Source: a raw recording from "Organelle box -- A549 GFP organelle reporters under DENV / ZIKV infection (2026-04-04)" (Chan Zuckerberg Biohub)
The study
Live human lung adenocarcinoma A549 cells, each well carrying one GFP-tagged organelle marker, were imaged in 3D every 6 h on a spinning-disk confocal, either uninfected or after adding Dengue or Zika virus. The collection allows organelles to be compared across these conditions.

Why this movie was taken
It is one field of well B6 (Zika virus), one of 18 Zika fields with this marker from wells B3 and B6; uninfected (B1, B4) and Dengue (B2, B5) wells share the layout and fixed contrast. It was not chosen for what it shows and may be uneventful. Left: GFP-tagged GOLGA2, a Golgi marker, as a maximum projection that may not span the cells' whole depth; gamma 0.7, and the brightest parts can saturate. Right: label-free phase, one plane. There are five frames, at 0, 6, 12, 18 and 24 h after the first; filming began a few hours after virus was added, exact delay and dose not given. 0.352 µm per pixel. No channel reports which cells are infected. Cells can move, divide or detach unseen between frames. Bleaching, drift and focus are uncorrected. Fields of one well may overlap and are not independent replicates.

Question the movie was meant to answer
Do the distribution, shape or brightness of the Golgi marker, or the cells' number and appearance in phase, change over 24 h in a Zika-exposed well, and if so, how and in which cells?

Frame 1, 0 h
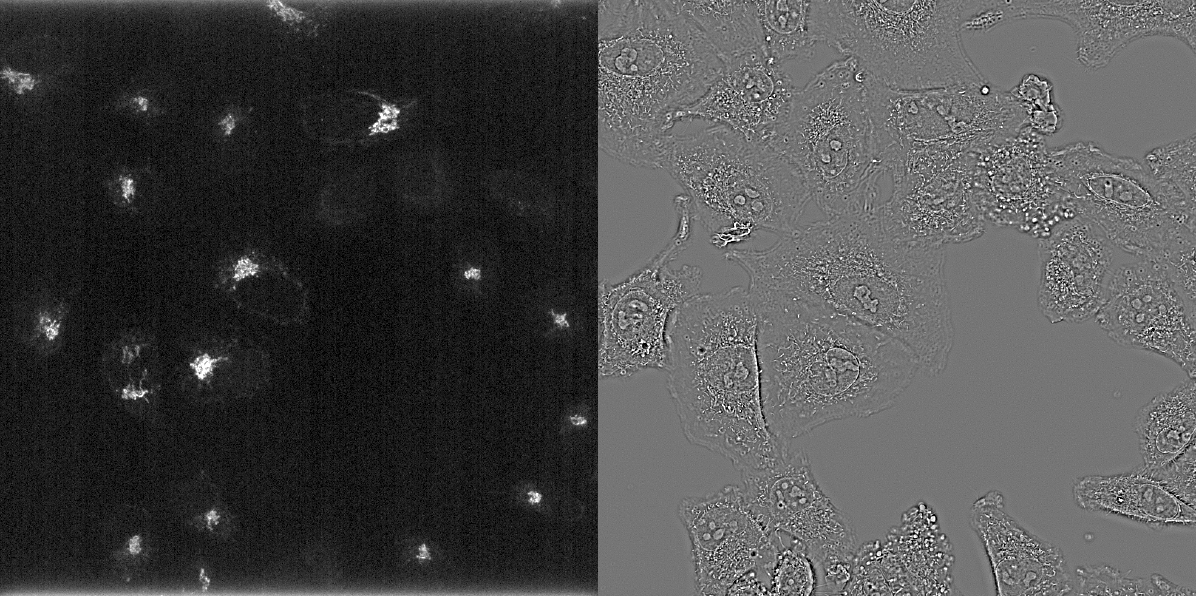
These A549 lung epithelial cells carry GFP on GOLGA2 (GM130), a matrix protein on the cis-Golgi face that helps tether vesicles arriving from the ER and link cisternae into a ribbon. In interphase, dynein normally gathers that ribbon near the centrosome beside the nucleus. Zika engages the same pathway: it replicates on remodelled ER, buds into the ER lumen, and sends its particles through the Golgi, where glycans are processed and furin cleaves prM. The experiment asks whether this load, or the cell's response to it, disperses, reshapes or dims the Golgi.

A few hours after virus addition, most labelled cells still hold a compact, knotted ribbon against one side of the nucleus, so there is no widespread dispersal. One large cell has two Golgi groups apparently on opposite sides of its nucleus, one trailing tubules; normal variation could produce this. Marker level varies widely: some cells show only faint haze or a perinuclear rim, probably reflecting uneven expression.

The cells are mostly flat and spread, with clear nucleoli, in a subconfluent sheet. Two are crowded with vesicles or blebs, and shrunken remnants lie nearby. These may be stressed or dying cells, but at this early stage nothing ties them to infection.

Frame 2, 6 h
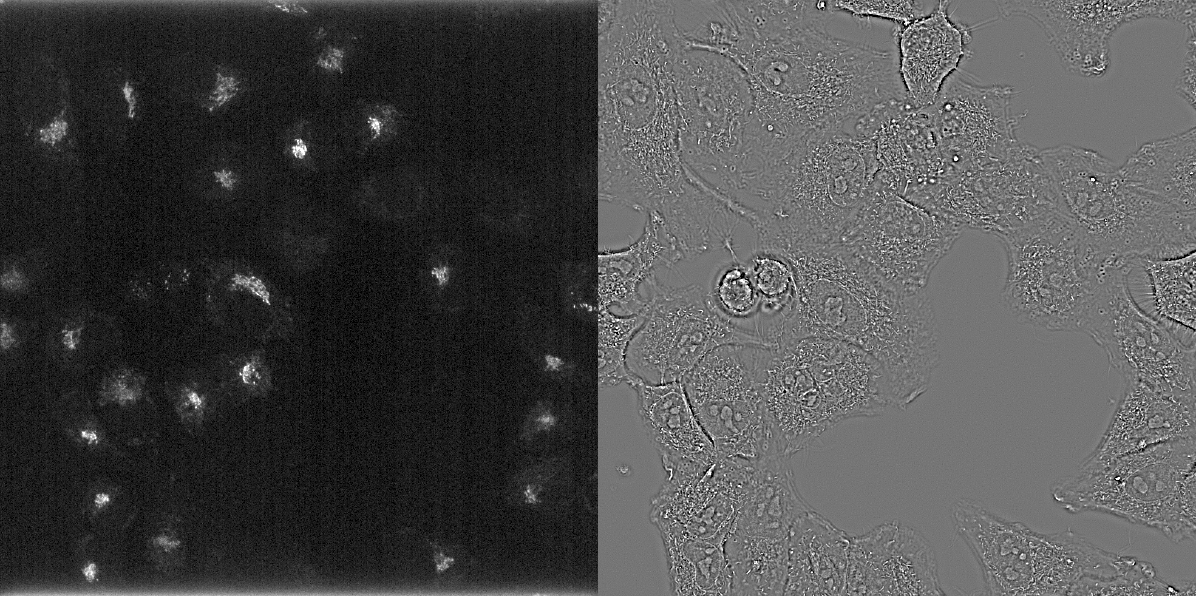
One cell has apparently just divided, giving the clearest Golgi dispersal so far a cause other than Zika. Among the spread cells, two similar-sized round cells now sit pressed together, and each holds only scattered GOLGA2 puncta instead of a ribbon. In other mammalian cells, CDK1 phosphorylates GM130 at mitotic entry, weakening its binding to the tether p115 and helping the ribbon break up; the fragments are shared between daughters and re-fuse after CDK1 falls. These are probably daughters before reassembly, although the division itself fell between frames and paired dying cells are not excluded.

Elsewhere most Golgi remain juxtanuclear. A large cell now holds its ribbon as a crescent along the nucleus, and a few others look looser or hazier, which could reflect normal remodelling, focus or early stress. The sheet has rearranged, so many cells, including the two-group one, cannot be traced confidently. The shrunken remnants are gone and heavily blebbed cells are less evident: no spreading cytopathic effect is visible yet.

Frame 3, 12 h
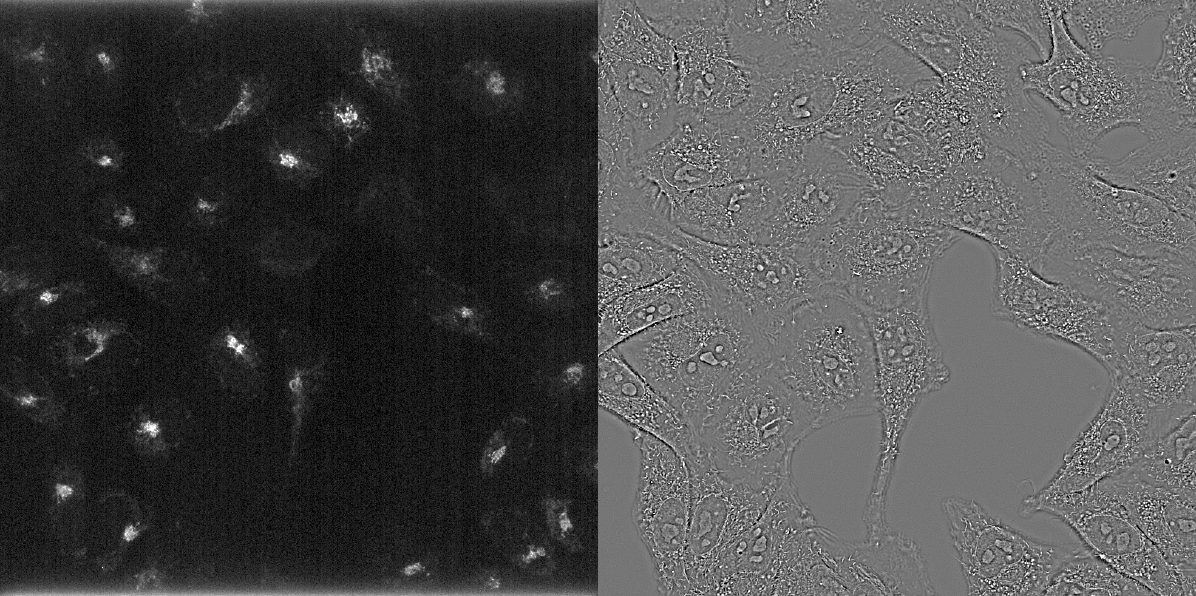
The sheet is still growing or spreading rather than breaking down. Cells have closed in on the open gap, and one has stretched a long, thin process across it. That cell's GOLGA2 forms a small ring beside the nucleus, on the side facing the process, with fainter signal running along it. Its Golgi is probably drawn out along microtubules, although some of the faint signal may be marker outside the Golgi.

The round pair is gone and no cell shows their scattered puncta. With no corpses in their place, this favours daughters that flattened and rebuilt their ribbons over paired death, but they cannot be traced and detachment remains possible.

Most cells keep compact juxtanuclear ribbons, and one large cell holds its ribbon as a crescent along the nucleus, a form already present. A different form now appears in another cell: its ribbon is pressed into an arc between the nucleus and a rounded, finely granular area that lacks nucleoli and sits in a dent of the nuclear edge. In human astrocytoma cells, Zika gathers ER into a replication compartment beside the nucleus, around the centrosome, and the Golgi drapes over its surface (PMC13517270). This cell is a candidate for that, but one cell is weak evidence. There is no obvious widespread vacuolation or rounding, so infection may still be early or sparse.

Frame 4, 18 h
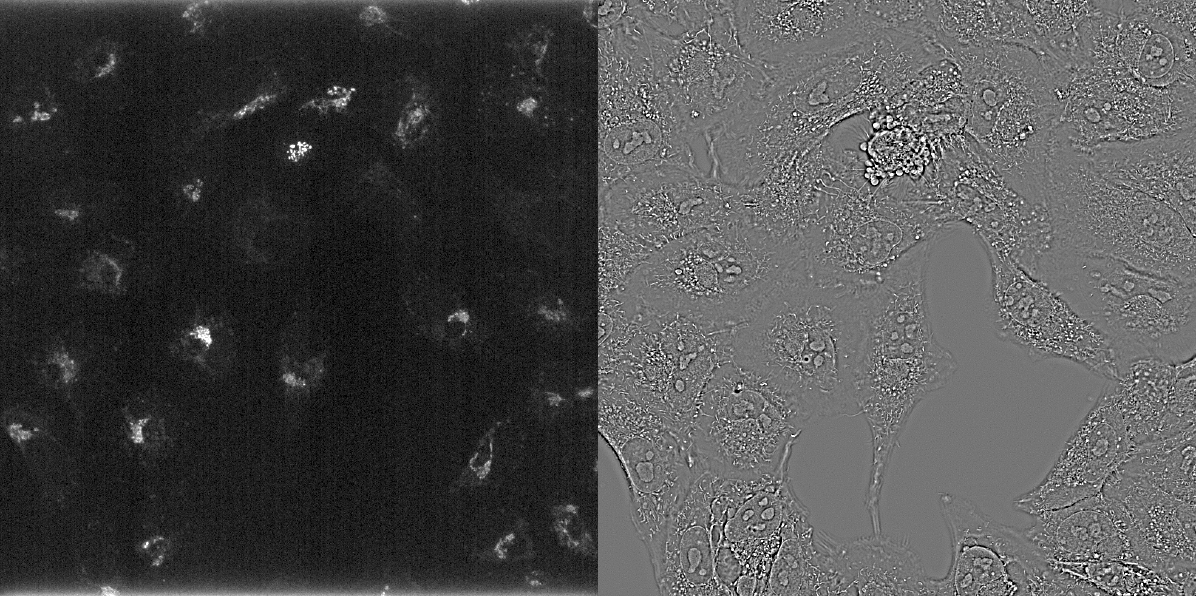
Golgi remodelling has become common among attached, spread cells. Ribbons that were mostly compact at 12 h are now arcs, rings or strings of beads, and the typical Golgi spreads about a third further from its centre. In at least six cells the arc hugs a rounded, granular area beside the nucleus, and some nuclei are flattened or dented against it. One of these is probably the cell that held only haze at 12 h. In other human cells, Zika's ER-derived replication compartment sits here and carries the Golgi on its surface (PMC13517270), so this is probably an infection effect. Uninfected fields at this hour keep compact ribbons, but no viral marker confirms it.

One cell is probably dying by apoptosis. In the upper sheet it has contracted and is ringed by large blebs, as when actomyosin squeezes a cell whose cortex is detaching. Its GOLGA2 is a tight cluster of bright beads; in other apoptotic cells, caspases cut golgins and GRASP65, breaking the ribbon. A blebbing mitotic cell is less likely but possible.

The cell body behind the long process has broadened, and its GOLGA2 is now a wider patch beside the nucleus. Signal along the process is gone although the process remains, so cell stretching alone does not explain the earlier extension. The gap persists.

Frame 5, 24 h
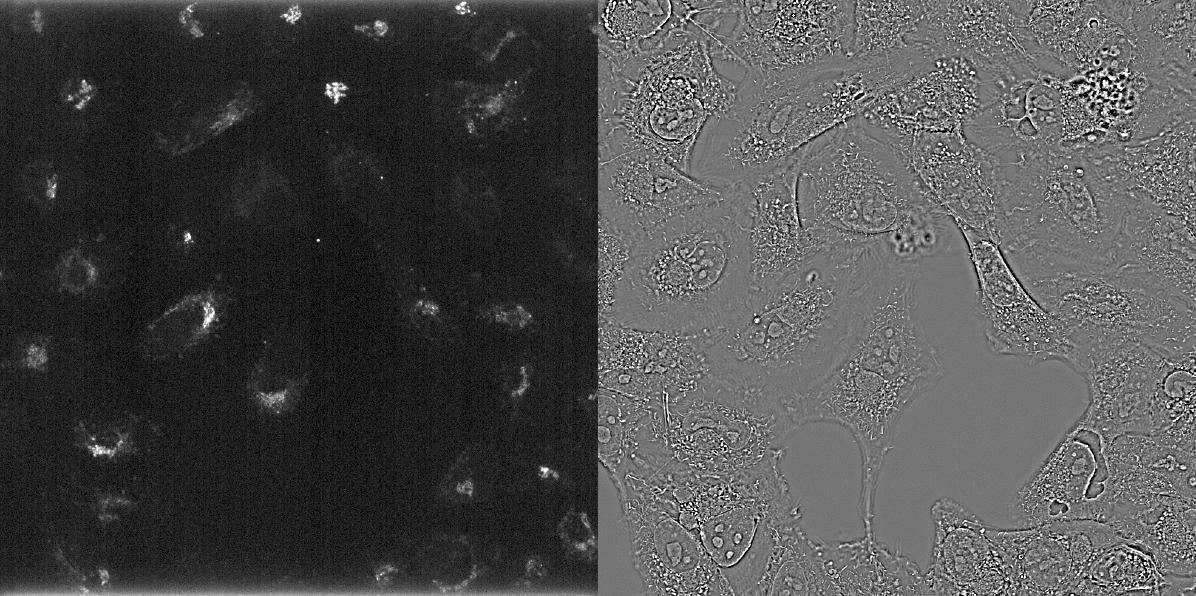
Golgi remodelling persists at about its 18 h level. Many ribbons still curve around a rounded, granular area beside the nucleus, roughly 8–10 µm across and free of nucleoli. In the process-bearing cell, the Golgi cups such an area rather than the nucleus, which is indented on its other side; in a large cell nearby, a bright cap of Golgi lies over another. These fit Zika replication compartments, which carry Golgi on their surface in other human cells (PMC13517270). Some ribbons stay compact, including one tight bright cluster, so cells differ in response or infection. The uninfected fields keep compact ribbons and show no comparable widespread cupping. Golgi signal is also dimmer at its brightest points, as expected if the ribbon loosens.

The blebbing cell has probably finished dying: it is gone from the upper sheet, and nearby, at the edge of the gap, lies a shrunken vesicle cluster with only a pinpoint of GOLGA2. A second cell, further along the upper sheet, is now crowded with large vesicles, with loose, scattered GOLGA2 beside or within it.

A few attached cells have sharply outlined clear crescents or folds against their nuclei, more conspicuous than before. Zika can drive ER-derived vacuolation (PMC6971992); ordinary vacuoles or nuclear folds are alternatives. The sheet stayed largely attached, with isolated deaths, and infection itself remains unmarked.

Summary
GM130 (GOLGA2) helps hold cis-Golgi cisternae in a ribbon, which dynein normally gathers beside the nucleus. Zika particles assembled at the ER pass through this Golgi, so infection could alter it. At 0 h most labelled cells held compact juxtanuclear ribbons. At 6 h a round pair contained only scattered puncta, probably daughters just after mitosis; by 12 h it was gone without corpses, consistent with ribbon rebuilding. Meanwhile the sheet filled much of its open space. At 12 h one cell's ribbon arched against a rounded, granular area denting its nucleus. By 18 h the change was common: ribbons loosened into arcs, rings or beads, often around such an area, and this persisted at 24 h. One cell stretched a process at 12 h with GOLGA2 along it; by 18 h the signal had withdrawn although the process remained, and at 24 h the Golgi cupped a juxtanuclear area. At 18 h a blebbing cell with beaded GOLGA2 was probably apoptotic, and by 24 h it had apparently left debris, although recovery from a blebbing division is not excluded. A second cell was then full of vesicles. Most cells remained attached.

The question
Yes, for the Golgi. Median ribbon spread (radius of gyration) stayed near 2.0 µm to 12 h, then rose to about 2.7 µm at 18 h and 2.6 µm at 24 h. Two other Zika fields, one from the same well and one from B3, rose similarly; three uninfected fields stayed at 1.8–1.9 µm at those times. The change is seen in attached, spread cells, not only in dividing or dying ones, but compact ribbons persist. Peak Golgi brightness fell by nearly half here, against 0–22% in the uninfected fields, so bleaching alone is an unlikely cause; loosening of the ribbon would contribute. In phase, open area fell from about 29% to 10% of the field, less completely than in uninfected fields, which nearly closed. Labelled Golgi rose from 18 to about 27 by 6–12 h and then levelled off, while the uninfected fields ended with 37–53, so growth was probably slower, though dim cells are missed. Blebbing or heavily vesiculated cells were few here. The contrast with uninfected wells makes a Zika effect likely, but no infection marker assigns it to individual cells, and few wells were compared.

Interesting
1. From 12 h, and in many cells at 18 and 24 h, the Golgi curves around a rounded, nucleolus-free, granular area beside the nucleus, roughly 8–10 µm across. It is distinct from the nucleus, which is often dented by it. In Zika-infected human astrocytoma cells, an ER-derived replication compartment forms here around the centrosome, with Golgi on its surface or at its core (PMC13517270). Confidence in the structure is high; in its viral identity moderate. Test with NS3 or dsRNA, ER, pericentrin and lamin staining, scored blind against uninfected wells.

2. Sharply bounded clear crescents press against a few nuclei at 24 h. They could be ER-derived vacuoles, as described in Zika infection (PMC6971992), or nuclear folds. Confidence that they appeared late is moderate; a viral cause is uncertain. Most cells are still attached, which fits A549 cells infected in another study, where adhesion began to decline at about 24 h after infection and was lost by about 60 h (PMC9431523). Test with an ER-lumen marker and longer filming.

3. Cells in the upper-middle sheet show only GOLGA2 haze or a perinuclear rim in every frame, probably reflecting low tag expression or autofluorescence rather than progressive dispersal; similar hazy cells occur in an uninfected field. Confidence is moderate, because identities are inferred from position. Test with antibody to GM130 and a second Golgi marker such as giantin.

